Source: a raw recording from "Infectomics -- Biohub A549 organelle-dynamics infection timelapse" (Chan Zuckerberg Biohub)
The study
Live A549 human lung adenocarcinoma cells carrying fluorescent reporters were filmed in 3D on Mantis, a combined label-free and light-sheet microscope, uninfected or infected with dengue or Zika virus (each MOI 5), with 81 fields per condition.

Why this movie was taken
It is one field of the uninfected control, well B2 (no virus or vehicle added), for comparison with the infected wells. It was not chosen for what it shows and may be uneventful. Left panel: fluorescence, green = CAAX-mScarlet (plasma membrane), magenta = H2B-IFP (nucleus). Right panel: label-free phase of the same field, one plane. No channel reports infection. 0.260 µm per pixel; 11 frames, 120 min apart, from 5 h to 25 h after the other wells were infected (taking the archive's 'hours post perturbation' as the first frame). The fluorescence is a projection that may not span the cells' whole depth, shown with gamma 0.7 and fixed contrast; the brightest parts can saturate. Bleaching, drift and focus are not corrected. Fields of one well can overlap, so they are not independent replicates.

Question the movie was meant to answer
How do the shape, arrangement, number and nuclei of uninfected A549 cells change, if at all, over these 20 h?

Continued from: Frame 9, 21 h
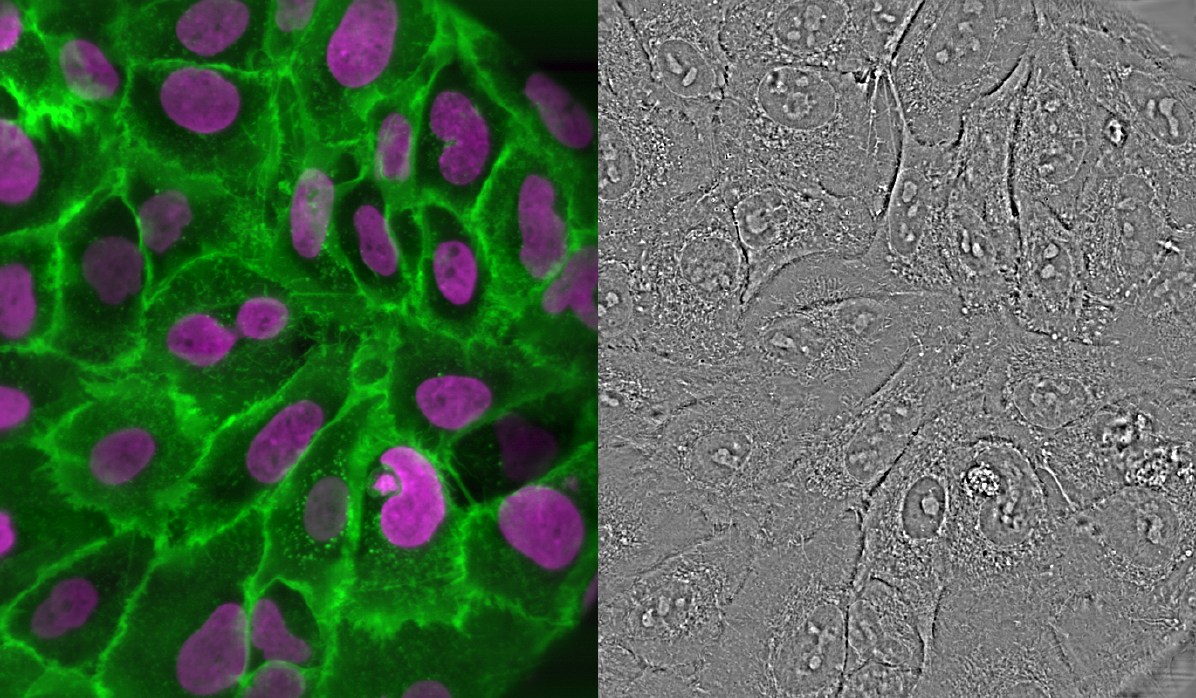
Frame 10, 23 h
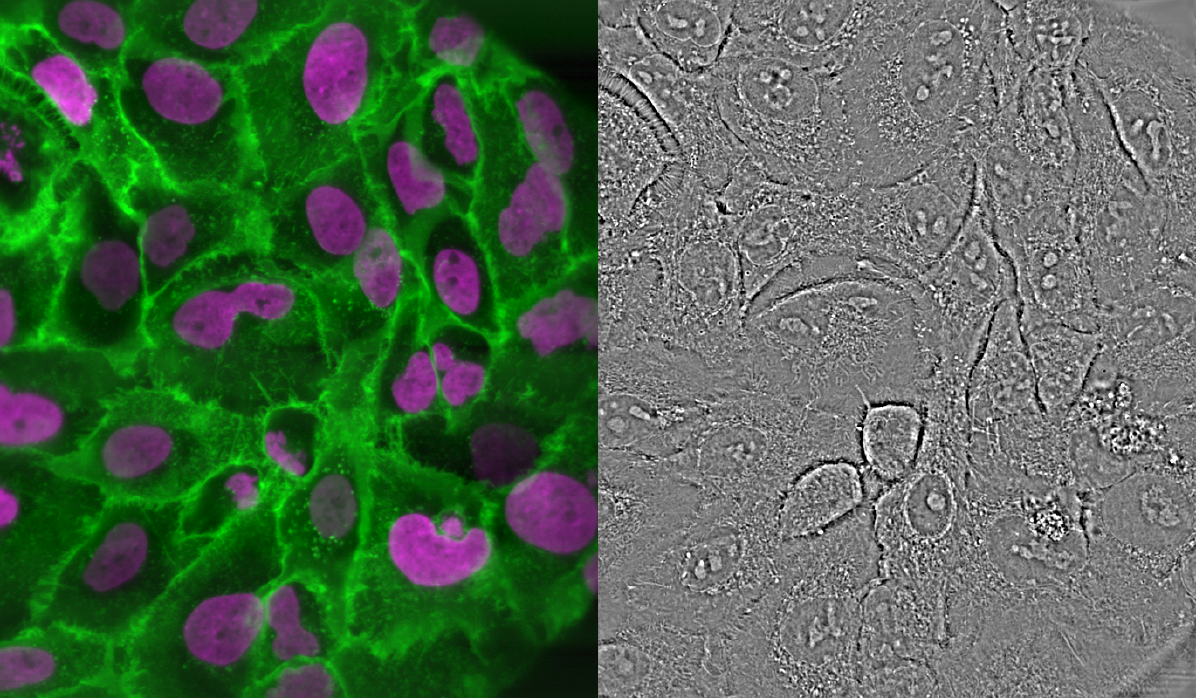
The control sheet is in a burst of division, its clearest yet. Near the centre, the cell with the elongated oval nucleus is gone, replaced by two rounded, strongly phase-outlined bodies that touch at one end. Each holds a compact, ragged H2B mass, fitting telophase daughters about to respread. To their upper right, the oval nucleus has probably given rise to two lobed nuclei split by a straight CAAX border. These cells are already flattened in phase, so they are likely further into G1, when lobed nuclei often smooth out as they expand. At the left edge, clumped H2B in a rounded cell fringed by radial fibres suggests a third mitosis, though the edge cuts it off.

The bilobed nucleus has rejoined through a broad waist, so the near-separation at 21 h was reversible stretching or a changed viewing angle. The bright nucleus turned again, with its rimmed H2B fragment and phase-granular clump moving together about 20 µm. The fragment has also faded, from more than 1.5 times the host nucleus's brightness to about 1.2 times. Loss of H2B by digestion would explain this, though a shift in depth could too.

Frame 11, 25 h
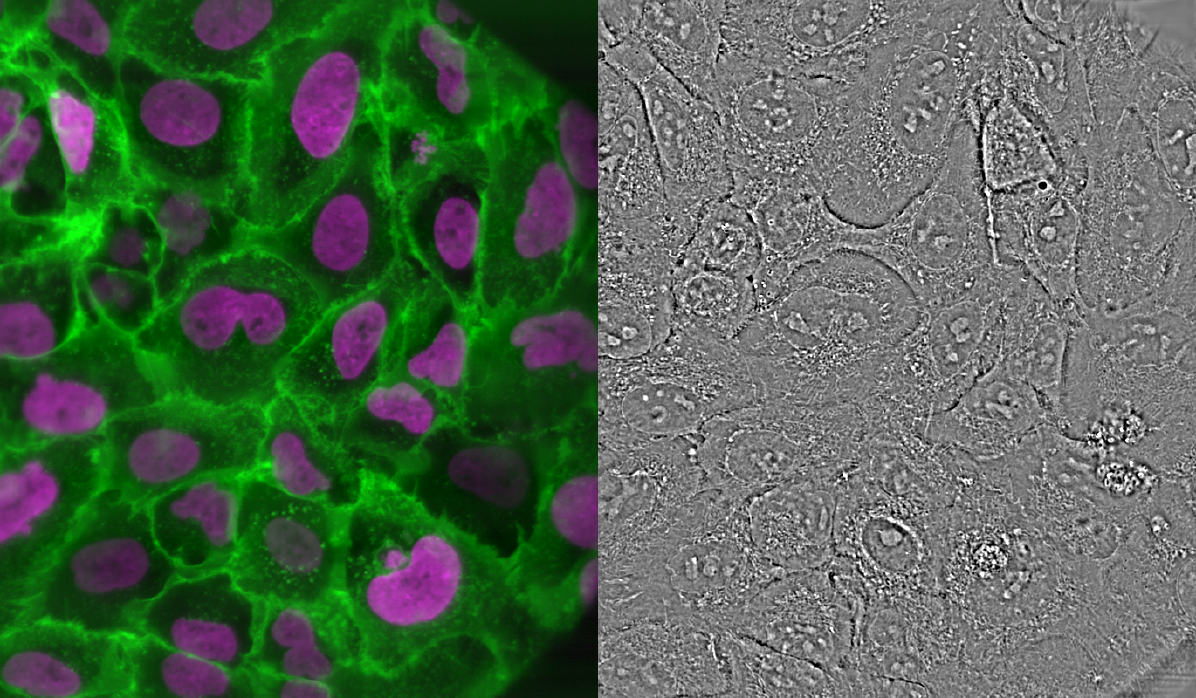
The control sheet is completing its burst of division and starting another. The two central telophase daughters have flattened back among their neighbours, and their ragged chromatin has expanded into lobed early-G1 nuclei. At the left edge, two nuclei separated by a CAAX border probably came from the clumped figure. At the lower edge, the large smooth nucleus has given way to two smaller ones facing each other across a new, straight border, so that cell divided as well. The left dim-nucleus cell has probably divided too: two smaller, faint nuclei now sit in adjoining, strongly outlined compartments, further evidence that it was alive.

In the upper group, condensed, ragged H2B in a newly phase-outlined cell suggests prometaphase. In the overlapping field the same cell is rounder, smooth-edged and shows still less H2B, so its chromosomes probably lie partly above the projection rather than being the fragments of a dying nucleus.

The bilobed nucleus keeps its bridge, with a deep notch between lobes of similar size. The still-faded H2B fragment and phase-granular clump again moved together, by about 17 µm.

Nearly forty nuclei are visible, including edge-cut ones, against about two dozen at 5 h. Division clearly contributed, perhaps with cells crawling in, giving a denser but still motile sheet whose irregular nuclei need no virus.

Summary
A549 cells form a remodelable epithelial sheet. Adhesion holds neighbours together while crawling and spreading close gaps, and dividing cells round up, split and respread. From 5 to 15 h this uninfected sheet mainly spread and rearranged. It completed one division by 7 h, and its bare substrate shrank steadily, from about 11% of the field at 5 h to 6% at 9 h and about 1% at 13 h, while neighbours exchanged places and CAAX-positive borders lengthened. Rounded cells or bodies lay on the sheet from the start: one or two probably settled as living cells, and two became granular clumps that stayed with other cells.

Division then became more evident. An upper-group cell divided by 17 h; a lower-edge cell went from prophase at 17 h to two daughters at 19 h. The blebbing pair at the right edge at 19 h was a late mitosis, which an overlapping field of the same well shows whole, and its daughters had respread by 21 h. At 23 h the centre held telophase daughters beside a probable recent pair, with a third mitosis at the left edge. By 25 h these had respread, a second lower-edge cell and probably a dim-nucleus cell had divided, and a likely prometaphase had appeared. Irregular nuclei persisted throughout.

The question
The movie answers partly. Shape and arrangement changed clearly: the ruffled, gapped sheet at 5 h became a nearly continuous mosaic by 15–17 h. Visible nuclei rose from about two dozen to nearly forty, and about ten divisions, seen or inferred, could account for most of the gain; but cells cross the field edges, so this is not a division rate. Another sparse field of this well also filled in and roughly doubled its nuclei, while one already covered at 5 h gained few. Most interphase nuclei stayed smooth and intact, while lobed, dim and fragmented-looking ones occurred without virus. No cell was seen to die, though the granular clumps are probably remnants of dead or dying cells. Two-hour gaps, projection and cell movement weaken tracking, and a few fields of one well cannot set the control's normal range or show how infection differs.

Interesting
First, a rounded body lay over a bright nucleus at 5 h, turned into a phase-granular clump, and from 13 h held an H2B-positive fragment against which the nucleus bent. The two moved together to 25 h, and the fragment faded at 23–25 h. This could be a dead or dying cell taken up and digested; crescent-shaped host nuclei are described for cell-in-cell structures in other tumour cells (PMC5624876). Confidence is moderate; a micronucleus among organelles is less likely. Lysosome (LAMP1) and lamin labels in 3D would separate these.

Second, the bilobed nucleus kept its two lobes for 20 h, nearly separated at 21 h and had a broad waist again at 23 h. Cytoskeletal squeezing of one compliant nucleus is plausible, perhaps after an earlier failed division. Persistence is clear, the cause uncertain. Lamin imaging, DNA content and actomyosin or microtubule inhibition would test it.

Third, a cell with a weak-H2B, sharply outlined nucleus and nearby CAAX-positive puncta apparently stayed undivided from 5 to 25 h while others divided. It may be slow-cycling or arrested, with puncta marking internalized membrane. Confidence is low; a FUCCI reporter, EdU and endosome markers would help.

